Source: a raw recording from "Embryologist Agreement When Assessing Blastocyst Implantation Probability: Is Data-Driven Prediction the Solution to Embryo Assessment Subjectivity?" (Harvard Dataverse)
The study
Embryologists and a data-driven model graded videos of human IVF embryos for implantation probability, to examine how well embryologists agree and how subjective embryo assessment is. There are no treatment or control groups.

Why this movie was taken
It is one recording of many, collected as material for grading and not chosen for any particular event, so it may be uneventful. It shows one living human embryo in a round culture microwell of a time-lapse incubator (EmbryoScope-type, inferred); the large ring is the well wall. Grey is label-free transmitted light at a single focal plane, so parts of the embryo may be out of focus. 481 frames, about 15 min apart, from 0.5 to 120.5 h on the instrument's clock (zero inferred to be insemination); frame 100 = 25.2 h, 200 = 50.3 h, 300 = 75.2 h, 400 = 100.3 h. The 715 source frames were resampled to even steps; a later part with no embryo in view was cut. Time labels are blanked, contrast is fixed, and there is no registration; abrupt whole-field changes are probably instrument or dish handling. Pixel size, insemination method, culture conditions, grade and outcome are not given. No stimulus is recorded.

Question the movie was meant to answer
What can be seen of this embryo's development over time, and when does its appearance change?

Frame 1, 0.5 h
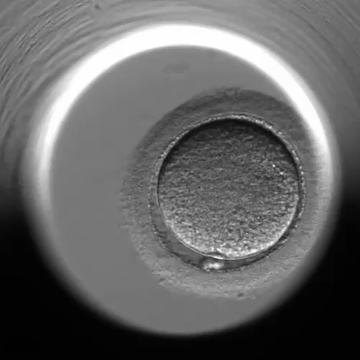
This is a single human egg at the very start of development, about half an hour after presumed insemination. One large cell, its cytoplasm evenly granular with organelles and vesicles, sits inside the zona pellucida, the thick glycoprotein coat that will hold the blastomeres together until hatching. Between them lies the narrow perivitelline space, widest beside a small body that is most likely the first polar body, which would mean the egg has finished meiosis I and reached metaphase II. The spindle itself cannot be seen without a label. No cumulus cells surround the zona, so the egg has been stripped, which fits sperm injection but does not prove it.

In human eggs generally, sperm PLCζ triggers calcium oscillations that release the metaphase arrest; a second polar body follows within hours, then two pronuclei, and first cleavage at roughly a day. Early divisions run on maternal stores, with major genome activation around the 4- to 8-cell stage, then compaction and blastocyst formation. The movie can time these steps by shape alone.

At present I see one undivided cell, no pronuclei and no clear second polar body. The slight surface bump beside the polar body may be cortex over the spindle, but one frame cannot show that. Fertilization is not yet demonstrated.

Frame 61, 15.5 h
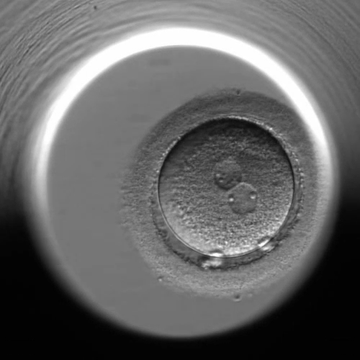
The egg has activated and become a zygote with two pronuclei. By 2.8-3.0 h a second small body buds into the perivitelline space, a short way along from the first. It persists, so it is most likely the second polar body, marking the end of meiosis II. Its position makes my earlier idea that the bump beside the first polar body overlay the spindle less likely. The cell shrinks within the zona as this body emerges: its diameter falls by about 5%, nearly all between 2 and 4.2 h, and then holds steady. The polar body is too small to account for that loss, so the cortex probably contracts and water moves into the perivitelline space, as activated eggs commonly do.

A faint pronucleus is discernible by 10.5 h, off-centre on the second polar body's side, so it is perhaps the maternal one. By 13.0 h two pronuclei touch near the centre, and at 15.5 h both are crisp, with small nucleolar precursor bodies. In human zygotes, microtubules from the sperm centrosome and dynein draw the pronuclei together, and DNA replicates inside them; neither is visible here. Two pronuclei support normal fertilization, though this single plane could miss another.

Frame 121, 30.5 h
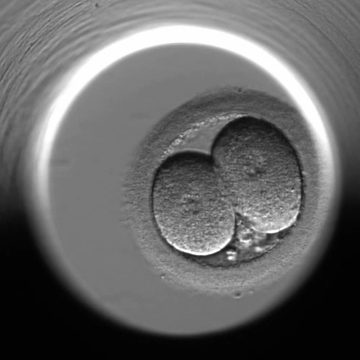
The zygote has completed its first mitosis and is now a two-cell embryo. While the pronuclei stay together they enlarge slightly, and the pair turns by about 30 degrees: its axis points close to the second polar body at 15.5 h and between the two polar bodies by about 23 h. By 23.0 h several nucleolar precursor bodies, especially in the pronucleus farther from the polar bodies, lie toward the shared interface. In human zygotes chromatin clusters there with them, near the centrosomes, which helps the spindle capture both parental genomes.

The precursor bodies blur out at 24.8 h while the pronuclear outlines remain, and both pronuclei are gone one frame later, at 25.0 h. That order fits mitotic entry, when rising CDK1 activity disassembles nucleoli and then dissolves the envelopes. The faint smooth central streak afterward may be the spindle zone. A furrow cuts in at 26.8 h and two cells are separate by 27.0 h, so mitosis took about 2 h; an actomyosin ring has presumably split the cell, along a plane passing near the polar bodies.

The two blastomeres are similar in size, and by 30.5 h each has a textured central patch, perhaps a re-forming nucleus, though no clear envelope is visible. Small bodies in the cleft beside the polar bodies suggest minor fragmentation.

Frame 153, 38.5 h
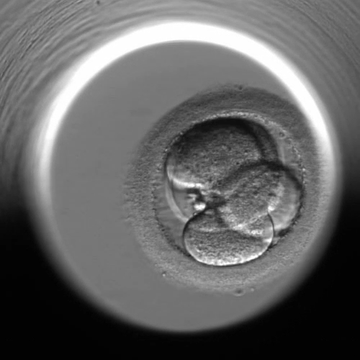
Both blastomeres have divided, one after the other, making a four-cell embryo. Two cells remain until 37.5 h. The blastomere farther from the tracked small body furrows first, at 37.8 h, giving a brief three-cell stage; its sister splits between 38.0 and 38.2 h. The lag is only about half an hour, so the sisters' cell cycles are nearly synchronous. The divisions come about 11 h after first cleavage, long enough for DNA replication.

The central patches persist through 35.8 h, supporting my idea of interphase nuclei. In the blastomere that divides first, the patch has given way to even granularity by 36.5 h, just over an hour before its furrow. That fits nuclear envelope breakdown before mitosis, though a nucleus leaving the focal plane could look the same.

From 31.8 h the blastomeres overlap more, and a small body, a polar body or fragment, shifts from the cleft across one blastomere's face while marks on the zona stay put. The cells have therefore shifted inside their coat. At 38.5 h three blastomeres are clear and the fourth shows as blurred outlines behind them; the overlap suggests differently oriented division planes and probably a tetrahedral packing.

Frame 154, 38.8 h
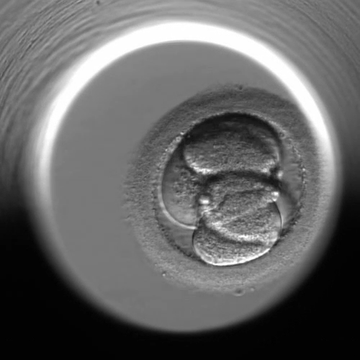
The embryo is settling into its four-cell arrangement, its blastomeres sliding past one another within about 15 minutes. The upper blastomere shifts sideways and its lower edge draws up, so it looks flatter at about the same width, uncovering a deeper cell beside it that was only a faint arc before. The middle blastomere draws away from the zona and lies more squarely over the lowest one. Marks on the zona stay in place, so the cells moved inside the coat.

Four outlines can now be followed, which strengthens the four-cell reading, although the overlapping edges leave some outlines incomplete. No new cleavage furrow is evident. I think this is relaxation after cytokinesis: cortical tension and weak adhesion let the daughters slide and deform against one another toward closer packing, as is common at this stage.

The uncovered cell has granules toward its middle and a clearer rim, perhaps organelles drawn inward after mitosis, though it is out of focus. Small bright bodies, probably fragments, remain in the clefts.

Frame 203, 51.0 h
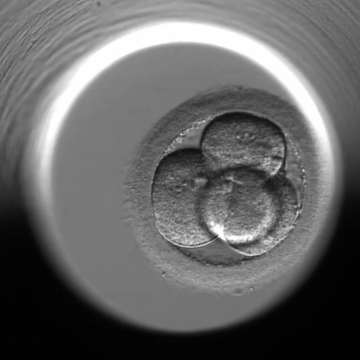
The embryo has settled into a tetrahedral four-cell packing and spends the interval in interphase. Most of the sliding is over by 40.8 h: one rounded blastomere lies across three others, which confirms four cells. The shape then barely changes, probably because adhesion and the zona hold this compact arrangement.

Nuclei now become readable. In the upper blastomere a smooth nucleus with a row of small bodies, probably nucleolar precursors, emerges from about 45 h and is clearest at 49.0 h. The left blastomere shows a similar cluster by 47.0 h, which shifts toward the upper cell by 51.0 h along with a neighbouring bright streak, so the cell or its contents may be turning. That cell's clear margin fills with granules by about 45 h, fitting organelle redistribution after mitosis, though it also came into focus.

No cell has divided some 12 h into this stage. DNA replication is expected in this interval, as is the approach to the major wave of embryonic transcription, which follows low-level activity already detected in one-cell human embryos (PMC8826644); neither is visible here. The persisting nuclei argue that at least these two cells have not entered mitosis.

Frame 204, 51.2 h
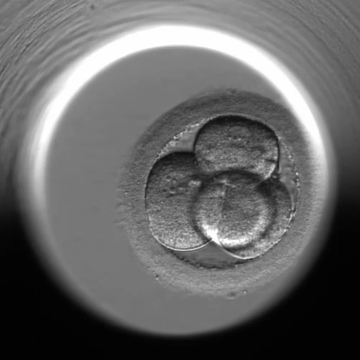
The embryo remains a quiet four-cell embryo, and no cell has divided since the last frame. The upper blastomere's row of nucleolar precursor bodies, distinct at 51.0 h, is no longer resolved at 51.2 h; a smooth, pale oval with a faint rim lies at nearly the same place, just toward the zona. The rim suggests the nuclear envelope is intact, and the simplest reading is that the nucleus has rolled or shifted slightly so that its precursor bodies sit out of the focal plane. In human cells nucleoli disassemble in prophase as CDK1 activity rises and ribosomal transcription stops, so early preparation for mitosis could look the same, but a single frame cannot support it. The left blastomere's cluster of small bodies remains sharp, which argues against a uniform focus change and suggests that cell is still in interphase.

The tetrahedral packing holds. The fine line across the overlying blastomere, present since about 40 h, is unchanged and its outline stays round, so I read it as a border between cells beneath rather than a furrow. The embryo and well moved together, which is handling or stage drift.

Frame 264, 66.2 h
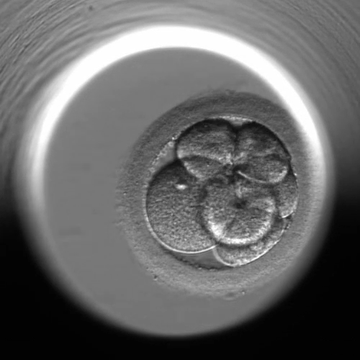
The embryo is in a staggered third round of cleavage and now has about six cells. The upper blastomere divides first. Its nucleolar precursor bodies are resolved again at 51.8-52.0 h, so their loss at 51.2 h was a shift in focus, not prophase. From 52.2 h the nucleus is no longer seen and the cell rounds up, probably in mitosis, and by 53.8 h a deep furrow separates two daughters. The deeper right-hand blastomere follows by 54.5 h, leaving one daughter bulging against the zona and another below. Small bodies gather in the central cleft, probably fragments shed or displaced during these divisions. After about 56 h the arrangement mostly settles.

The left blastomere remains large and has not divided some 28 h after the four-cell stage appeared; no furrow is clear in the overlying cell either. Slower DNA replication or a checkpoint delay could explain the lag. The left cell becomes rounder and evenly granular, with no nuclear cluster visible from about 63 h through 66.2 h. Mitotic rounding and envelope breakdown would look like this, but three hours is longer than the mitoses seen so far, so a nucleus out of focus is more likely. Cell borders remain distinct, so compaction is not evident.

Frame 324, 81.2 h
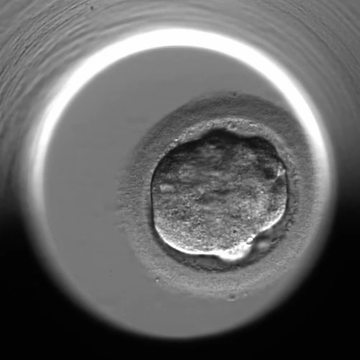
The embryo goes from separate cleaving cells to a compacted morula. Divisions resume first, in a burst: at 68.0 h the overlying cell pinches into two lobes, new furrows appear on the right by 68.2 h, and about eight or more outlines are visible by 68.8 h. The left cell's outline shrinks somewhat at the same time and a clear margin appears, so it may have budded off a hidden daughter, but it stays large through 76.2 h and no clear equal division is seen.

Central borders first blur at 73.2-74.2 h, but from 75.5 h rounded cells and small surface blebs or fragments stand out again, so early adhesion is probably reversible, perhaps interrupted by mitotic rounding. Then contacts spread quickly: the notches between cells shallow by 78.8 h and largely vanish by 81.2 h, as the mass draws away from the zona. In human embryos, cortical actomyosin tension pulls cells together while E-cadherin holds the contacts; the cells do not fuse. Small bodies left outside the lower right margin are probably excluded fragments or a cell. No blastocoel is visible.

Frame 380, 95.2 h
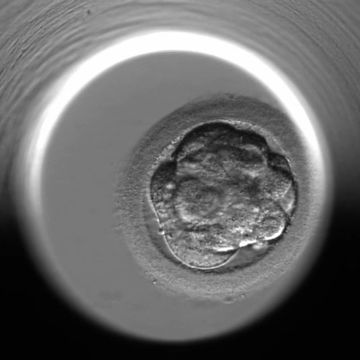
The embryo reaches its tightest compaction, then loosens again. Through 86-87 h, cortical tension and adhesion still seem to dominate: the outer margin smooths, cell borders fade, and the mass draws farther from the zona along its upper side. At 87.2 h that margin breaks into lobes, and by 87.8 h a rounded cell with its own sharp border bulges from it. By 90.5 h cell borders reappear inside. Between 91.5 and 92.0 h a deep notch splits the lower pole between two rounded cells, either a division or two cells letting go. By 93.0 h rounded cells bulge all round the margin, leaving a pocket at the lower left. A thin outline then closes over this pocket, and by 95.2 h the mass again fills most of the zona.

This is probably a wave of mitotic rounding, in which dividing cells stiffen and loosen their contacts, although I cannot identify individual divisions with confidence. Weakened adhesion, or fluid beginning to part the cells, could look similar.

At 95.2 h a smooth, thin-edged bulge occupies the lower pole. It may be a flattening outer cell or an early fluid pocket, but no definite blastocoel is visible, and the zona has not clearly thinned. The compaction at 81.2 h was therefore not a stable endpoint.

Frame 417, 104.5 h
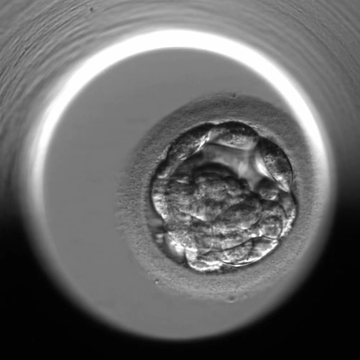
The embryo begins cavitation, turning from a morula into an early blastocyst. Until about 97 h it is still solid; at 97.5-97.8 h small clear gaps open near the right margin, between a thinning outer cell and the interior. By 101.5 h clear spaces flank rounded cells there, and by 103.0-104.5 h a larger cavity extends beneath the upper outer cells, crossed by taut bridges that are probably cell contacts being pulled apart.

In mammalian embryos, outer cells seal with tight junctions and pump sodium inward with Na⁺/K⁺-ATPase, so water follows; in mouse, several fluid pockets form at the base of the outer cells and then merge into one blastocoel (PMC6912163). The separate spaces here, first seen under outer cells, fit that route, but one plane cannot show whether they connect.

The thin outer cells are probably early trophectoderm; the cells opposite the cavity may include the future inner cell mass. The granular lower bulge recedes by 98.2 h while fluid gathers elsewhere, so it was probably a cell rather than an early cavity. The zona has not clearly thinned, so expansion has barely begun.

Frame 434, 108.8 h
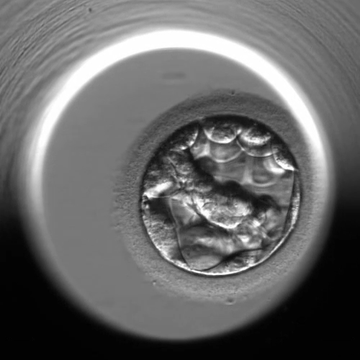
The embryo has moved from early cavitation to a nearly full blastocyst, as fluid accumulates faster than its cells can stay packed. The upper cavity looks smaller around 106.0 h, as cells shift or round into the focal plane, just when a second clear space opens at the lower pole. Both then enlarge through 108.8 h, leaving a granular band of cells slung between them. They may join out of plane, or the band may be bridging a single blastocoel.

The pocket at the lower left fills by about 106 h, and the scalloped outline becomes a smooth circle pressed against the zona. Rising fluid pressure probably stretches the outer cells into a sealed trophectoderm, very thin along the right and lower margins while upper cells still bulge inward. The embryo's diameter grows by about 7%, roughly a fifth more volume if near-spherical. The zona's outer edge moves out only about 2%, nearly all after 107 h once the embryo presses on it, so the coat begins to thin slightly.

The lower region I suggested might include the inner cell mass is now largely hollow; the central band is a better candidate, though without lineage markers its fate is unproven.

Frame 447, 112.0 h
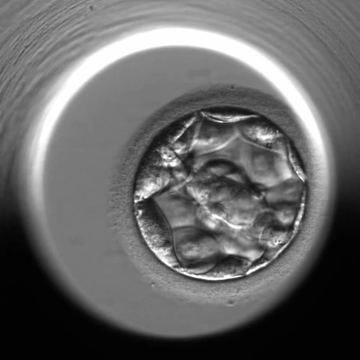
The embryo is now expanding as a sealed blastocyst, with fluid still entering faster than it leaks and no collapse. It gains a further 8-9% in diameter, which means roughly a quarter to a third more volume if it is near-spherical. The zona's outer edge moves out less, so the coat is being stretched and is measurably thinner.

The trophectoderm responds by spreading. The rounded upper cells flatten from about 110 h, and the topmost is a thin lens by 112.0 h; their borders straighten into polygonal outlines, as expected for an epithelium under tension. The lower left cell stays thick, so stretching is uneven.

The central band is also pulled: its lower edge becomes straight and taut by 110.5-111.0 h, with strands reaching toward the lower right wall. By 111.5-112.0 h it looks more like a compact oval, perhaps because right-hand contacts gave way, though focus could contribute. This strengthens it as an inner cell mass candidate. Small rounded cells at the lower right may be dividing or recoiling.

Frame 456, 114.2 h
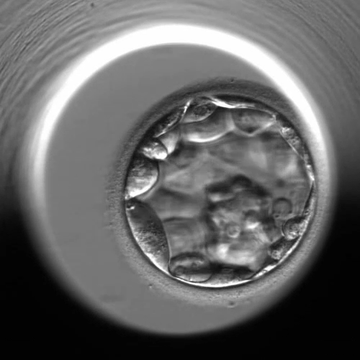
The blastocyst keeps expanding without collapse. Its diameter grows by about another tenth, roughly a third more volume if near-spherical, while the zona's outer edge moves out by only about 4%, so the coat stretches and thins further.

The main reorganisation is in the inner cell mass candidate. Its taut link to the upper left wall is present at 112.0 h and lost by 112.8 h; the band then rounds into a compact clump and moves toward the lower right by 113.5-114.2 h. Growing fluid pressure probably broke weak contacts, letting cortical tension and cell-cell adhesion gather the cells. The clump probably stays anchored to the trophectoderm, perhaps out of plane, so my idea that right-hand contacts gave way looks less likely.

In the upper right trophectoderm, one cell outline becomes two between 112.8 and 113.0 h, perhaps a division. A lower-left cell flattens against the wall, while its thick neighbour still resists stretching. Small rounded cells at the right persist beside the clump; their fate is unclear.

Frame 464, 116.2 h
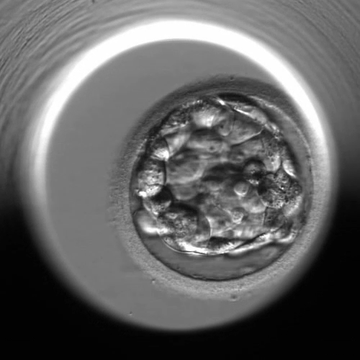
The blastocyst collapses abruptly after continuing to expand. Through 116.0 h its diameter gains about another 6-7% and no gap opens at the zona. By 116.2 h, at most about 15 minutes later, the embryo is roughly a fifth narrower, so it has lost perhaps half its volume if near-spherical, and fluid-filled space separates it from the zona below and to the right.

The sealed trophectoderm probably leaked at a junction, letting pressurised blastocoel fluid escape while cortical tension pulled the cells inward; in mouse, dividing trophectoderm cells can weaken such seals. The leak site is not visible. Previously thin wall cells are now thick and rounded. The zona also shrinks and thickens, which shows that its stretching was largely elastic; no breach or hatching is evident.

From 115.0 h the inner cell mass candidate spreads and appears linked leftward to the wall again, supporting continued anchorage. After collapse it cannot be separated from overlapping trophectoderm. Such collapses are often followed by re-expansion, but that is not yet shown.

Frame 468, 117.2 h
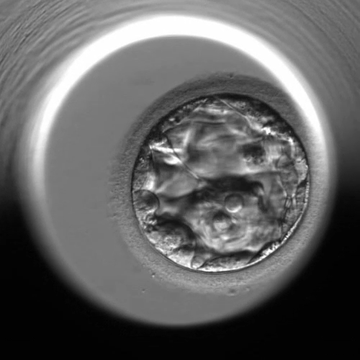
The blastocyst has resealed and is refilling, which confirms the re-expansion that my last note left open. The gap beneath it narrows by 116.5 h, is almost shut by 116.8 h and is gone by 117.0 h. The embryo widens by nearly a tenth, regaining about a quarter to a third in volume if near-spherical. The zona's inner boundary shrinks slightly meanwhile, so slow elastic recoil helped close the gap, and the embryo remains smaller than before collapse.

Recovery this fast suggests a small, transient leak: junctions probably closed again while sodium pumping drew water back in. The trophectoderm restretches, with the rounded, granular right-hand cells flattening between 116.5 and 117.0 h; the lower left cells stay thick.

The inner cell mass candidate becomes distinguishable again as a broad clump in the lower half. A fine, taut strand ties it to the upper left wall from 116.5 h, again supporting anchorage. A round body on it persists, perhaps a cell or vacuole.

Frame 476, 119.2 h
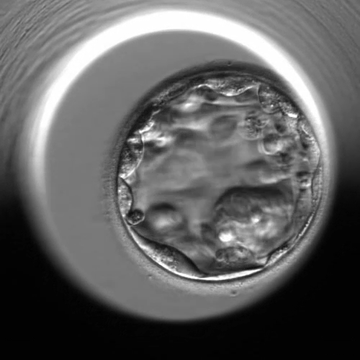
The resealed blastocyst keeps pumping without another collapse. It widens by about 15%, roughly half again in volume if near-spherical, which probably brings it back close to its pre-collapse size. The zona's outer edge moves much less, so the coat is stretched thin again, and no breach is visible.

The inner cell mass candidate repeats its earlier behaviour. The taut strand to the upper left wall fades by 118.2 h and is no longer seen at 118.5 h. The clump's broad leftward extension then gives way by 119.0 h, leaving a rounded mass at the lower right and a separate bulge to its left. Fluid pressure probably stretched these contacts until they failed or slid out of focus, and cohesion rounded the clump. I had taken the strand as anchorage, but it looks more like a temporary tether; the lasting attachment is probably at the lower right.

The thick lower left trophectoderm finally flattens. Small rounded bodies cluster at the upper right by 119.0 h and are less conspicuous at 119.2 h, perhaps dividing or blebbing cells.

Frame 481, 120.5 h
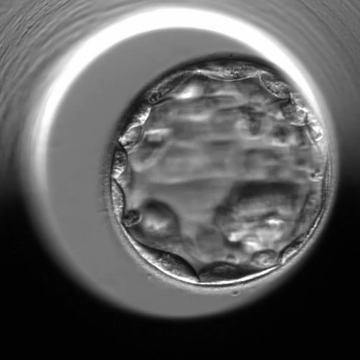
The blastocyst ends the recording, about day 5, as an expanded blastocyst that is still accumulating fluid inside its zona. Its diameter grows by a further 8% or so, roughly a quarter more volume if near-spherical, with no second collapse. The zona's outer edge moves out only about 3%, so the coat thins again, but no breach or hatching is visible. The seals have therefore held against rising stretch since the leak.

The trophectoderm keeps spreading: the scalloped upper cells smooth into long, thin lenses by 120.2 h. The small rounded bodies at the upper right are distinct until 119.8 h, then become fewer and blurred; they are probably cells flattening into the wall, or fragments leaving focus. Stretching remains uneven, as lower cells still bulge inward.

The inner cell mass candidate stays at the lower right as its upper edge blurs, supporting lasting attachment there. The left bulge remains separate, and its identity is unclear. A granular body beside it persists, perhaps an excluded or dying cell.

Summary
A human egg becomes an expanded blastocyst in about five days, first by dividing its cytoplasm, then by binding its cells together and inflating them. A probable second polar body appears by 3.0 h, as the egg shrinks by about 5%, and two pronuclei by 13.0 h, which supports normal fertilization. Both pronuclei are gone by 25.0 h, and two cells are present by 27.0 h. Two divisions half an hour apart give four cells by 38.2 h. The third round is staggered: it starts by 53.8 h, pauses at about six cells, and gives about eight or more by 68.8 h.

Adhesion and cortical tension compact the embryo by 81.2 h. It loosens again from 87.2 h, then forms fluid spaces from about 97.5 h. Outer cells, presumably sealed and pumping ions, stretch into a trophectoderm and thin the zona. A collapse at 116.2 h halves the volume and is followed by rapid refilling to the earlier size by 119.2 h, probably after the leak resealed. At 120.5 h the blastocyst is expanded, unhatched, and has an inner cell mass candidate at the lower right. Pumping, junctions and cell identities are inferred from other work.

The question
The movie answers the question clearly for the main stages and partly for cell-level detail. The embryo's appearance changes at pronuclear formation (10.5-13.0 h), pronuclear loss and first cleavage (25.0-27.0 h), the second cleavages (37.8-38.2 h), staggered third cleavages (53.8-68.8 h), compaction (78.8-81.2 h), loosening (87.2-95.2 h), cavitation (97.5-104.5 h), expansion (to 116.0 h), collapse (116.2 h) and re-expansion (116.5-120.5 h). The frames at 0.5, 38.8, 95.2, 114.2 and 120.5 h show the overall course.

Overlapping cells in one focal plane leave exact counts after four cells, some divisions and the inner cell mass uncertain. Hatching is not seen, and implantation potential cannot be judged from this recording alone.

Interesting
First, the compacted morula loosens from 87.2 h before cavitating. The loosening is clear; its cause is not. Another embryo of the same set also appears to round up again near 87-90 h after partly compacting, so this may not be peculiar to one embryo. A wave of mitotic rounding would predict chromosome condensation in the bulging cells, whereas weakened adhesion would predict reduced junctional E-cadherin without mitosis. Three-dimensional imaging of labelled chromatin and E-cadherin in consented research embryos could separate them.

Second, the blastocyst collapses within about 15 minutes, and the gap beneath it closes within an hour. The event is certain; a brief junctional leak is likely but unseen. The zona's outer diameter drops by about 5% at once and about 2% more over the next half hour, then grows again as the embryo refills, so the coat behaves as an elastic shell with a slower component. Faster imaging with a fluid tracer and a ZO-1 reporter could locate the leak, while blocking Na⁺/K⁺-ATPase should slow refilling.

Third, the inner cell mass candidate twice loses a taut link to the upper left wall and rounds up, at about 112.8 h and 118.5 h. This could mean that expansion tests its adhesions and sets its final position. I am moderately confident, since focus could contribute. Optical sections with NANOG and GATA3 markers, plus laser cutting of the strands, would test identity and tension.

